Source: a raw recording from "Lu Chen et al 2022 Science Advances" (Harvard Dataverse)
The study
The authors imaged calcium in the barrel cortex of six awake head-fixed mice while stimulating the face with air, heat or von Frey filaments, with whiskers intact or trimmed off. Their code scores stimuli, whisking and wiping.

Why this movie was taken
It is one excerpt of many sessions, not chosen for its content and possibly uneventful. C57 mouse c2h5, whiskers intact, is on a wheel. A halogen lamp heats the whisker pad noxiously; it is on in frames 21-45 (121.4-126.4 s) and 120-145 (141.3-146.3 s). A one-photon miniscope images synapsin-GCaMP6f in layer 2/3 around the C2 barrel. Large left: local dF/F, brighter with more calcium, smoothed, broad background changes subtracted (black = each pixel's 30th percentile, white = +7.6%); vessel outlines there can come from motion or blood volume. Top right: raw fluorescence, same field, half size. Bottom right: camera view of the mouse, log contrast, nearly dark with the lamp off; whisk cycles are not resolved. There are 160 frames of 0.2 s (mean of 4 at 20 Hz), covering 117.4-149.4 s of a 29-min recording. Brain panels are rigidly motion-corrected; contrast is fixed per panel. Camera sync is approximate, so sub-second lags are unreliable. Pixel size unknown.

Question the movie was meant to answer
Does local calcium activity in barrel cortex change around noxious heating of the whisker pad, where and when, and how does any change relate to the mouse's visible behaviour?

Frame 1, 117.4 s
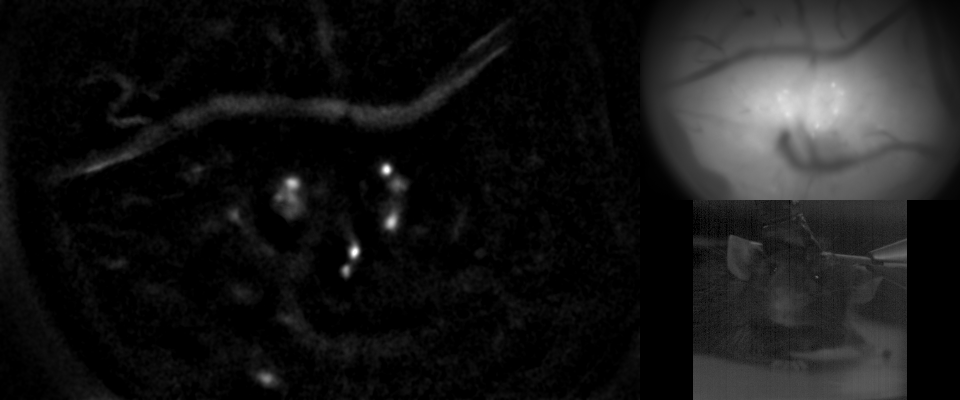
Layer 2/3 neurons around the C2 barrel already show patchy activity about 4 s before the lamp comes on, so the cortex is not silent at baseline. A few compact GCaMP6f sources, probably single cells or small groups, stand above their own low levels in dF/F, while most of the field stays near baseline. The brightest cluster coincides with the bright cells in the raw image, between the large surface vessels.

Whisker and facial skin afferents normally reach this cortex through the trigeminal brainstem and thalamus. Layer 2/3 cells combine that drive with local inhibition, motor input and arousal signals. Spikes let calcium in, and GCaMP6f reports it over hundreds of milliseconds; synapsin does not select one neuronal class, so excitatory and inhibitory cells may both contribute. Noxious heat should recruit thermal nociceptors in the pad, but whisking, wiping or arousal could change the same neurons.

The mouse's face and ears are dimly visible, with no forepaw evident at the snout, though one frame cannot establish stillness. The ongoing activity may be spontaneous or follow whisking that the camera cannot resolve. The bright vessel outline reflects a blood-volume change or residual motion rather than neuronal calcium, a warning for reading later frames.

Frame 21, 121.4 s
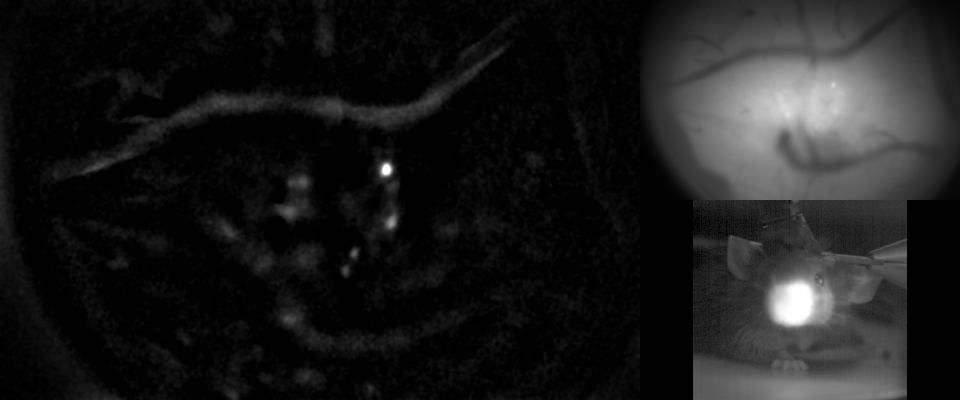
Before the lamp comes on, different layer 2/3 cells take turns being active while the mouse rests. Most compact sources that were bright at 117.4 s decline over the next 3 s, including the central pair and the isolated source far below them. Within the cluster on the other side of the pair, activity passes from one source to its neighbour by 118.8 s, and another source near the lower vessel peaks just after 120 s. The forepaw and the wheel stay motionless throughout, so running does not drive this turnover; it is probably spontaneous or related to unresolved whisking, with GCaMP6f calcium decaying between bouts.

At 121.0 s, one frame before any lamp light, one source starts to rise weakly. A probable cell above it that had dimmed then brightens sharply from 121.2 s, the frame with the lamp's first glow. The raw field changes by no more than its earlier fluctuations, which argues against lamp light leaking in. Skin needs longer to warm, so heat is an unlikely cause; a response to the light, early arousal or another spontaneous bout fits better, though sync is approximate. The forepaw stays on the wheel with no wiping visible; the glare hides the snout itself.

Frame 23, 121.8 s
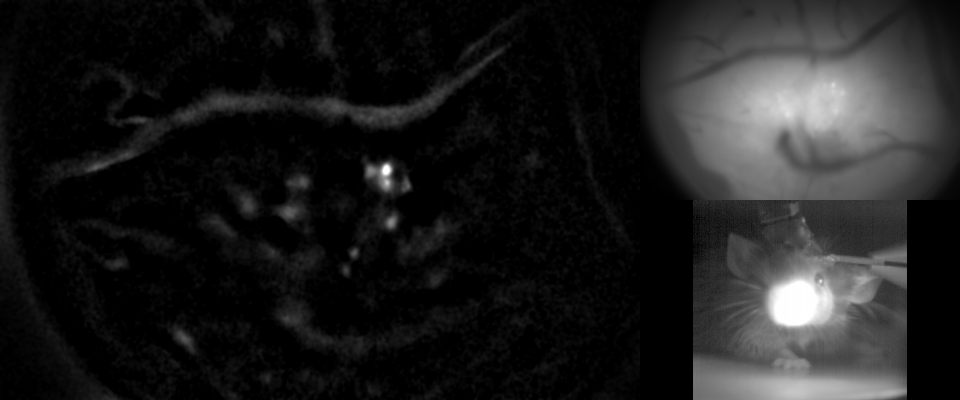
Layer 2/3 activity becomes a local ensemble during the first 0.4 s of lamp light. The cell that brightened at onset stays bright, and neighbours beside and just below it join in, weakly by 121.6 s and clearly by 121.8 s. A source beside the central pair and an isolated one far from the cluster also rise, while others near the lower vessel fade, so the response is selective rather than a field-wide increase.

Shared thalamic input and local excitation could recruit such neighbours together, with GCaMP6f adding some lag. Noxious heat is only one candidate drive, because the pad has probably barely begun to warm. The whiskers change from faint streaks to a distinct fan and the ear outline shifts slightly, which suggests facial movement, although the brightening lamp also makes whiskers easier to see. Whisker touch or movement, or arousal from the light, could therefore produce this activity. The forepaw stays down, so wiping does not explain it.

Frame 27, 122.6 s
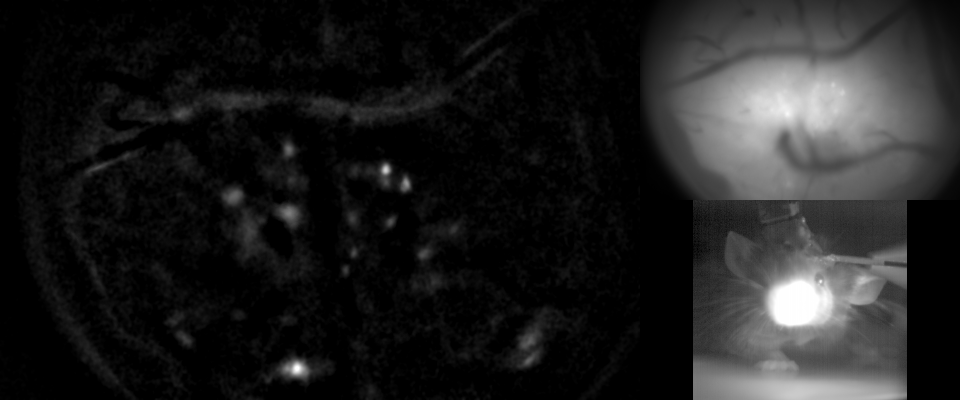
As the mouse starts to step, layer 2/3 and its surroundings brighten together, so recruitment spreads from the first local ensemble to much of the field. The forepaw slides with the wheel at 122.0 s and steps by 122.2-122.4 s; no paw reaches the snout. Between 122.0 and 122.6 s the raw fluorescence rises by about 12% across one side of the field and about 4% elsewhere. The rise is diffuse and too fast and bright for blood absorption, so it is probably neuropil and out-of-focus neuronal calcium; the local dF/F view removes most of it. Fine vessels stay equally sharp, which argues against a simple focus shift.

In the first ensemble, the leading cell and the neighbour just below it fade gradually, while the one beside them peaks around 122.0-122.2 s before dimming. A distant source near the lower edge appears by 122.4 s and is strong at 122.6 s, when a rounded source beside the diffuse rise also stands out. In other mice, running with whisking activates barrel cortex far more than whisking alone (PMC6565743), so running is the likeliest driver, perhaps as an escape from warming skin, though the timing cannot show which came first.

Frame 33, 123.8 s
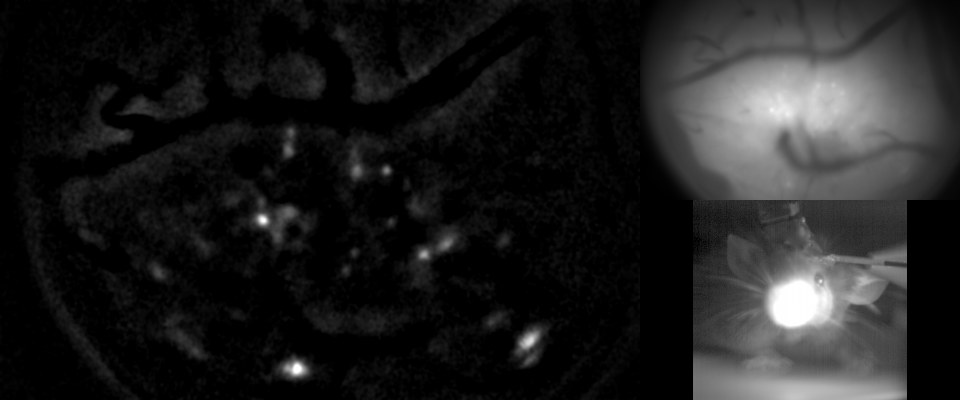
Layer 2/3 activity passes to new cells while the mouse runs: its forepaws change position almost every frame, as in stepping, and none visibly reaches the snout. The first ensemble keeps fading. A new neighbour beside it turns on at 123.0 s and peaks around 123.2-123.4 s; across the central region, another cell appears at 123.0 s and climbs through 123.8 s as the rounded source next to it declines. The lower-edge source stays strong, suggesting sustained firing. The streaky patch, which I suspected was motion, persists as two compact lobes, making neuronal calcium more likely.

The diffuse brightening begins to recede after 123.2 s, and the large upper vessel and its branches turn from bright to dark. The raw vessel itself dims, and by more than the tissue beside it, so brighter neuropil cannot explain the change; fine vessels elsewhere keep their sharpness, which makes a focus shift unlikely. Rising blood volume absorbing more light is the best account, as expected a second or so after running starts, since locomotion dilates cortical arteries (PMC7556878), but the vessel's type is unknown. Warming skin may now add nociceptive drive, but running and whisking could explain this recruitment equally well.

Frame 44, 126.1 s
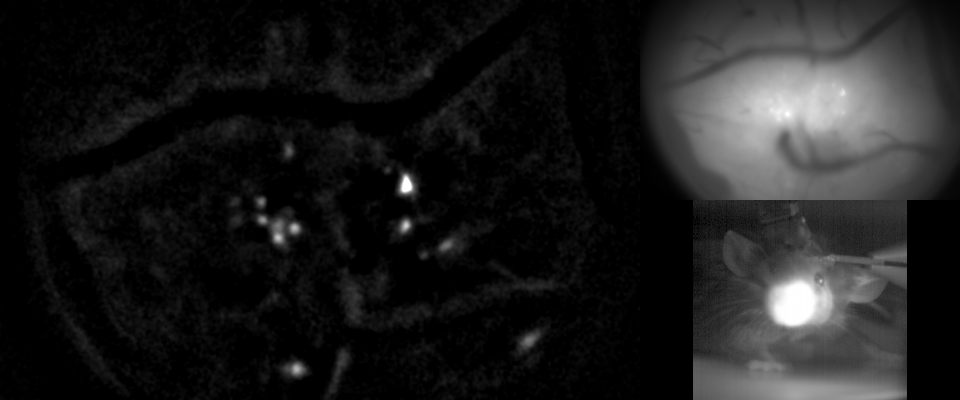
Layer 2/3 keeps passing activity between neighbouring cells as heating nears five seconds, rather than building one sustained ensemble. Near an elongated pair of sources, a cell appears at 124.2 s, is strong from 124.6 to 125.2 s, then declines as another above it emerges by 125.7 s and becomes the brightest at 126.1 s. That last source is also distinct in the raw image, supporting real GCaMP6f calcium. In the cluster across the central region, one neighbour joins by 125.0 s, then two others strengthen by 126.1 s. The lower-edge source fades slowly.

The diffuse raw fluorescence recovers by 125.0 s and then stays level, still strongest on the side that led at running onset. It therefore does not climb with warming as a diffuse heat response should. The forepaws keep shifting as in stepping, so whisker and running signals remain at least as plausible a drive as nociception; no wiping is visible.

The upper vessel stays dark while the lower vessel changes little, so the two vessels probably differ in type or depth and in their blood-volume response.

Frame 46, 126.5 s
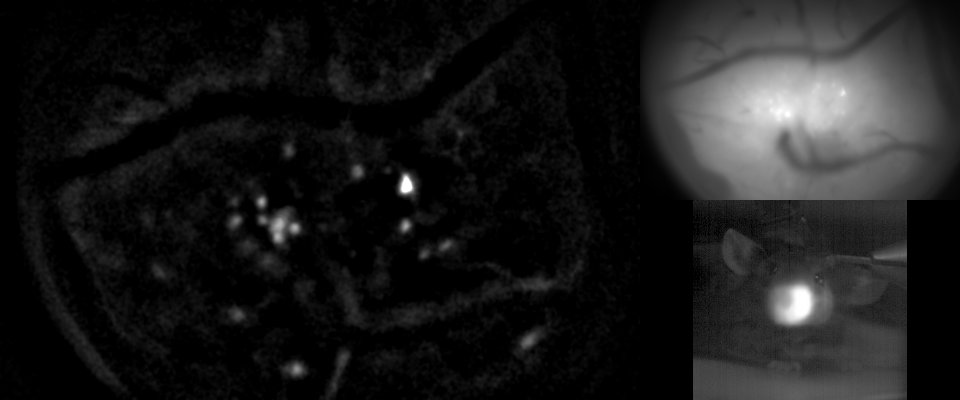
Layer 2/3 keeps recruiting cells as the lamp dims, so the end of heating brings no immediate shutdown. In the cluster, one outlying neighbour brightens by 126.3 s and fainter ones appear below it by 126.5 s. Two sources farther away emerge weakly at 126.3 s and become compact by 126.5 s, when another turns on between the cluster and the brightest cell. That cell stays at the display ceiling, hiding any further rise, while the elongated pair weakens.

The raw field brightens at the same time, by about 4% over the side that led at running onset and about 1% elsewhere. A rise as the lamp dims is the opposite of light leakage, and its lopsided spread matches the earlier running-related rise, so renewed locomotor or arousal drive probably contributes. The skin cools more slowly than the lamp fades, so nociceptive input may continue too. New sources cannot be lingering calcium alone.

The forepaw still changes position and none is seen at the snout. The whiskers fade with the illumination, so their disappearance does not mean whisking has stopped.

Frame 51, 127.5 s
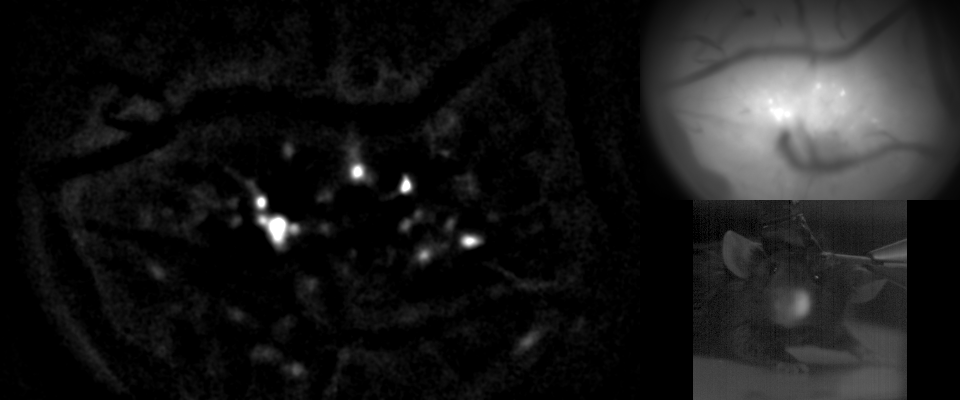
In the second after the lamp cuts out, layer 2/3 activity grows stronger instead of subsiding. The source between the cluster and the previously brightest cell climbs from 126.5 s, dips, then reaches the display ceiling by 127.5 s. Within the cluster, diffuse activity gives way from 127.1 s to a dominant source at the ceiling, and two neighbours on its outer side climb with it, so several members of the group fire together while more distant outliers weaken. Beyond the elongated pair, a new cell turns on sharply at 127.3 s, with a weaker neighbour rising beside it. The earlier brightest cell and the lower-edge source fade slightly.

The diffuse raw fluorescence peaks at 127.1 s, again highest on the side that led at running onset. These rises imply fresh firing, probably fed by running-related arousal or whisking, with still-warm skin a possible addition.

The lamp's glow on the snout decays smoothly rather than stopping at once, as a cooling filament would, so warming tapers. The forepaw steps at 126.5-127.1 s, then holds one position to 127.5 s. No wipe is visible, so late activity need not reflect wiping.

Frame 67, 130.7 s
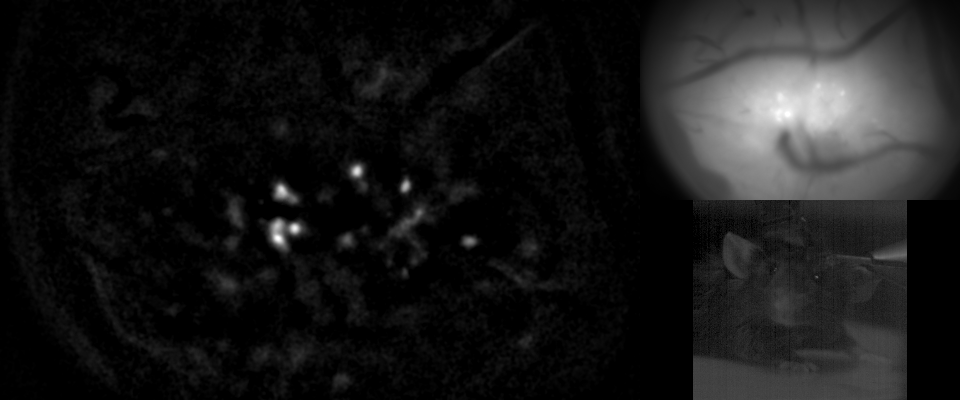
Layer 2/3 activity weakens after heating but does not stop while the mouse keeps stepping. The cell that switched on at 127.3 s falls by 128.5 s, and the cluster's dominant source leaves the display ceiling after about 129.5 s. As it does, it separates into two lobes, so the dominant source I described was probably at least two neighbouring cells. A neighbour beside it brightens until 130.1 s, while an irregular source above the cluster flashes on at 128.7-128.9 s, fades and returns at 130.1 s.

Around 129.9-130.1 s, several separated cells rise together, including two that had faded, then mostly dim by 130.7 s. The raw field brightens with them, now as strongly in the centre as at the side. Decaying GCaMP6f cannot explain that rebound; it implies renewed, widespread firing. It coincides with the end of stepping: the forepaws move until about 130 s, then stay planted. The transition to rest, whisking or arousal is therefore a more plausible drive than residual warmth. No wipe is visible.

The upper vessel's darkening eases but does not fully reverse, consistent with blood volume recovering. The lamp's glow is gone by about 128.5 s, when the snout is as dim as before heating.

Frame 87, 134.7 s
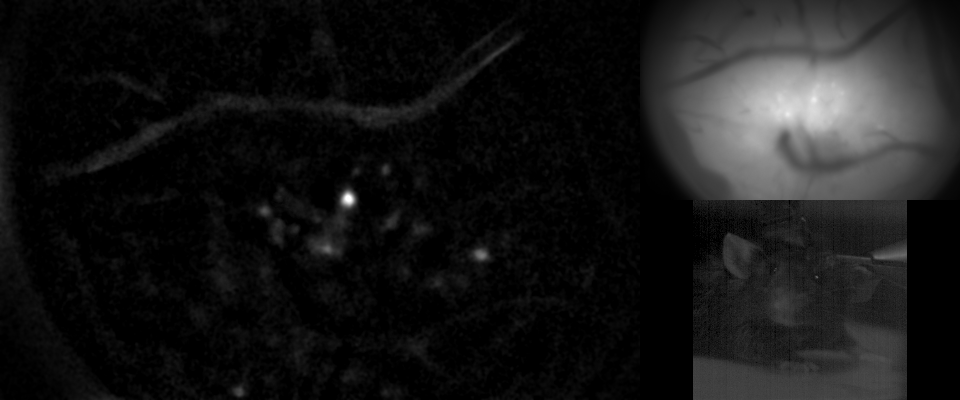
Layer 2/3 winds down as the mouse rests, while its strongest activity passes to a new cell. The cluster's cells dim over these 4 s, as do the separated cells that had rebounded, and the diffuse raw fluorescence falls across the field by about 5%. Stepping has stopped since about 130 s, so this decline fits the withdrawal of running-related drive, with the signal falling over several seconds. Between the fading cells, a compact source absent at 132.1 s is bright by 132.7-132.9 s, falls to about half by 133.7 s and is brighter than before by 134.5 s. That re-rise implies repeated firing rather than one GCaMP6f transient decaying. A diffuse patch beneath it rises at the same time but then fades, so it is probably local neuropil or out-of-focus cells under partly separate drive. Farther out, another compact source strengthens by 134.5-134.7 s.

The mouse's posture barely changes and no wipe is visible. With the lamp off for 8 s, spontaneous turnover or unresolved whisking now seems likelier than heat. The upper vessel lightens again by 132-133 s and then holds, consistent with blood volume falling after running. The snout's faint brightness is the same as before the lamp, so it is ambient light rather than continued heating.

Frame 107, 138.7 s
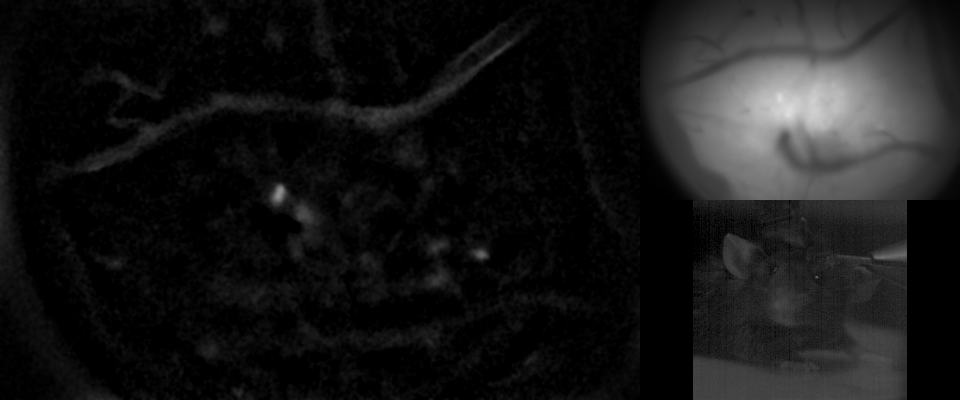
Layer 2/3 is in a quieter state of sparse turnover, with only a few cells active at a time. The cell that dominated at 134.7 s fades steadily until it is lost in faint diffuse signal by 138.1 s. An irregular source off to the side is bright at 135.3 s and nearly gone by 136.1 s, when a compact cell and its neighbour have switched on together. The compact cell almost disappears by 138.1 s while its neighbour persists, so their firing separates after a shared start. By 138.7 s it brightens again in a more elongated shape, probably from renewed firing that includes an adjacent cell. A distant source also returns, with weaker neighbours.

The lamp has been off for over 12 s and the mouse's posture barely changes, so neither heat nor gross movement is needed for this turnover; recurrent cortical activity or unresolved whisking could sustain it. It gives a useful baseline for the next heating: a few cells switching on will not by themselves indicate a heat response.

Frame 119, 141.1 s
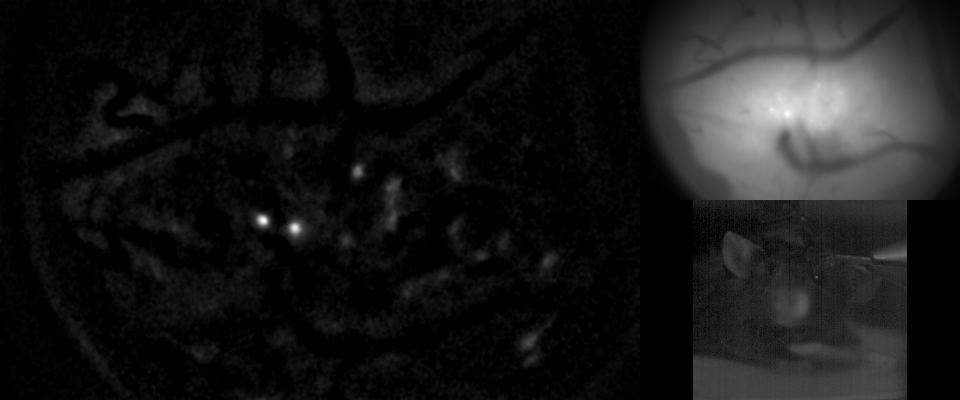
Layer 2/3 switches from sparse turnover to a broader active ensemble before the second heating, after the mouse starts to move. The forepaw lifts at about 139.3 s, and larger body and body-wheel changes follow from 139.9 s. A new compact cell begins to rise at 139.7 s and peaks around 140.3 s. Two neighbouring cells then emerge and climb through 140.9-141.1 s, becoming distinct in the raw image too, while an elongated group beside them rises weakly by 140.7 s. A two-lobed patch near the lower edge peaks around 140.3-140.5 s, then fades.

Diffuse raw fluorescence rises with these cells, by about 8% on the side that led during the earlier running and about 4% elsewhere. The upper vessel then turns from bright to dark between 140.3 and 141.1 s, as it did from about 123 s. This whole sequence, without heat, shows that movement or its arousal is sufficient for one-sided diffuse activation, new cells and probable blood-volume rise, and weakens the case that warming caused the first spread. The snout brightens only at 141.1 s with the lamp's first glow, so the coming heating acts on an already active cortex.

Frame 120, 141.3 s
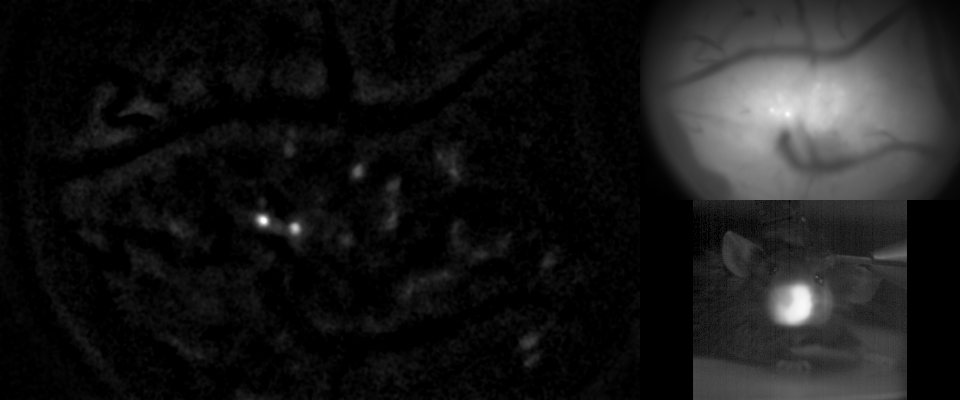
Layer 2/3 carries its existing ensemble into the second heating, with no broad new response as the lamp lights the snout. The two neighbouring cells that climbed before onset remain the strongest, although one dims slightly. The elongated group and the two-lobed patch near the lower edge also weaken, while a small source between the pair and the upper vessel becomes only a little clearer, too small a change to call recruitment.

This is what I would expect so early: the skin has had at most a fraction of a second to warm, and GCaMP6f adds its own lag. The bright pair most likely still reports the movement- or arousal-related firing that preceded the lamp, so its calcium cannot be credited to heat. The raw field does not brighten with the lamp, again arguing against light leakage.

A forepaw becomes discernible low at the wheel, well away from the snout. It may have stepped there or simply be better lit, but no wipe is visible.

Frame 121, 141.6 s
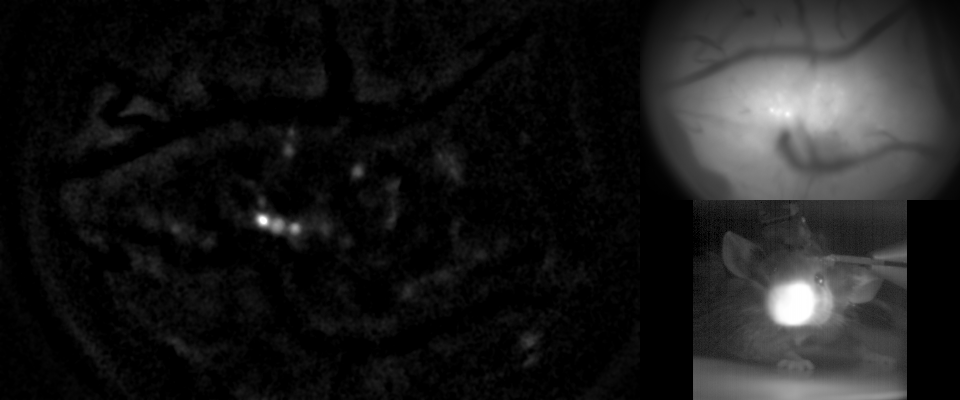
Layer 2/3 adds a cell to the ensemble that was already active, rather than starting a separate heat response. Between the two strongest neighbours a third compact source appears, and the raw image now shows it beside them, which supports real GCaMP6f calcium. The cell on one side of it stays bright while the other dims slightly, so the three are not simply rising together. The small source near the upper vessel also becomes clearer, strengthening what I had thought too small to call recruitment, while the elongated group fades further.

Shared input or local excitation could bring in this middle cell. The pad has been lit for only about 0.3 s, so noxious warming is an unlikely main drive; firing carried over from the earlier movement, whisking or arousal by the light fits better.

The forepaw is now plainly resting on the wheel where it was dimly seen before, so it was probably just better lit. The whiskers become visible too, but that does not show that whisking began. No wipe is visible.

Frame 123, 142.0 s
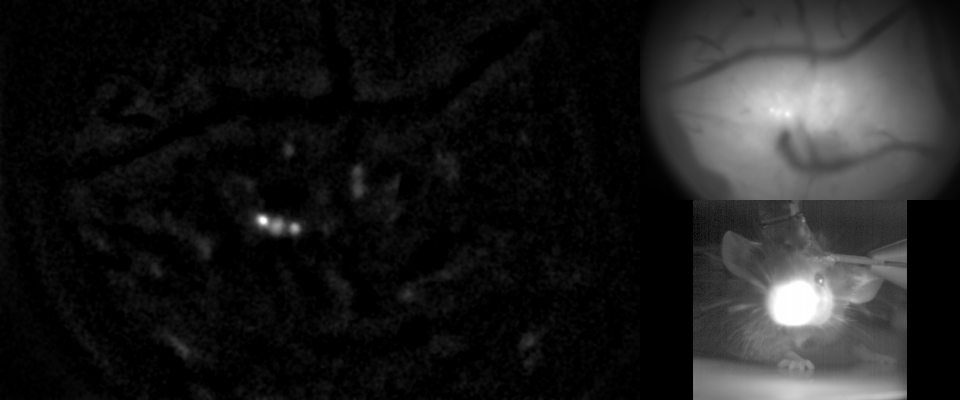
Layer 2/3 mostly sustains its existing ensemble through the first 0.7 s of lamp light, with one small local addition. The row of three neighbouring cells stays bright, which implies continued firing or slowly decaying GCaMP6f calcium. Across the central region, an already active source gains a partner just below it by 141.8 s, and the two are similarly bright at 142.0 s. Meanwhile the source near the upper vessel fades, so the recruitment I credited to it was brief. The new pair differs from the cells that joined at the same stage of the first heating, so neither set yet looks like a repeatable heat response.

The whiskers probably move: those spread below the ear at 141.8 s have left that position by 142.0 s, which better lighting cannot explain. Whisking signals or arousal could therefore recruit the new cell, with early warming a possible addition. The forepaw stays planted on the wheel, so neither stepping nor wiping accompanies this change.

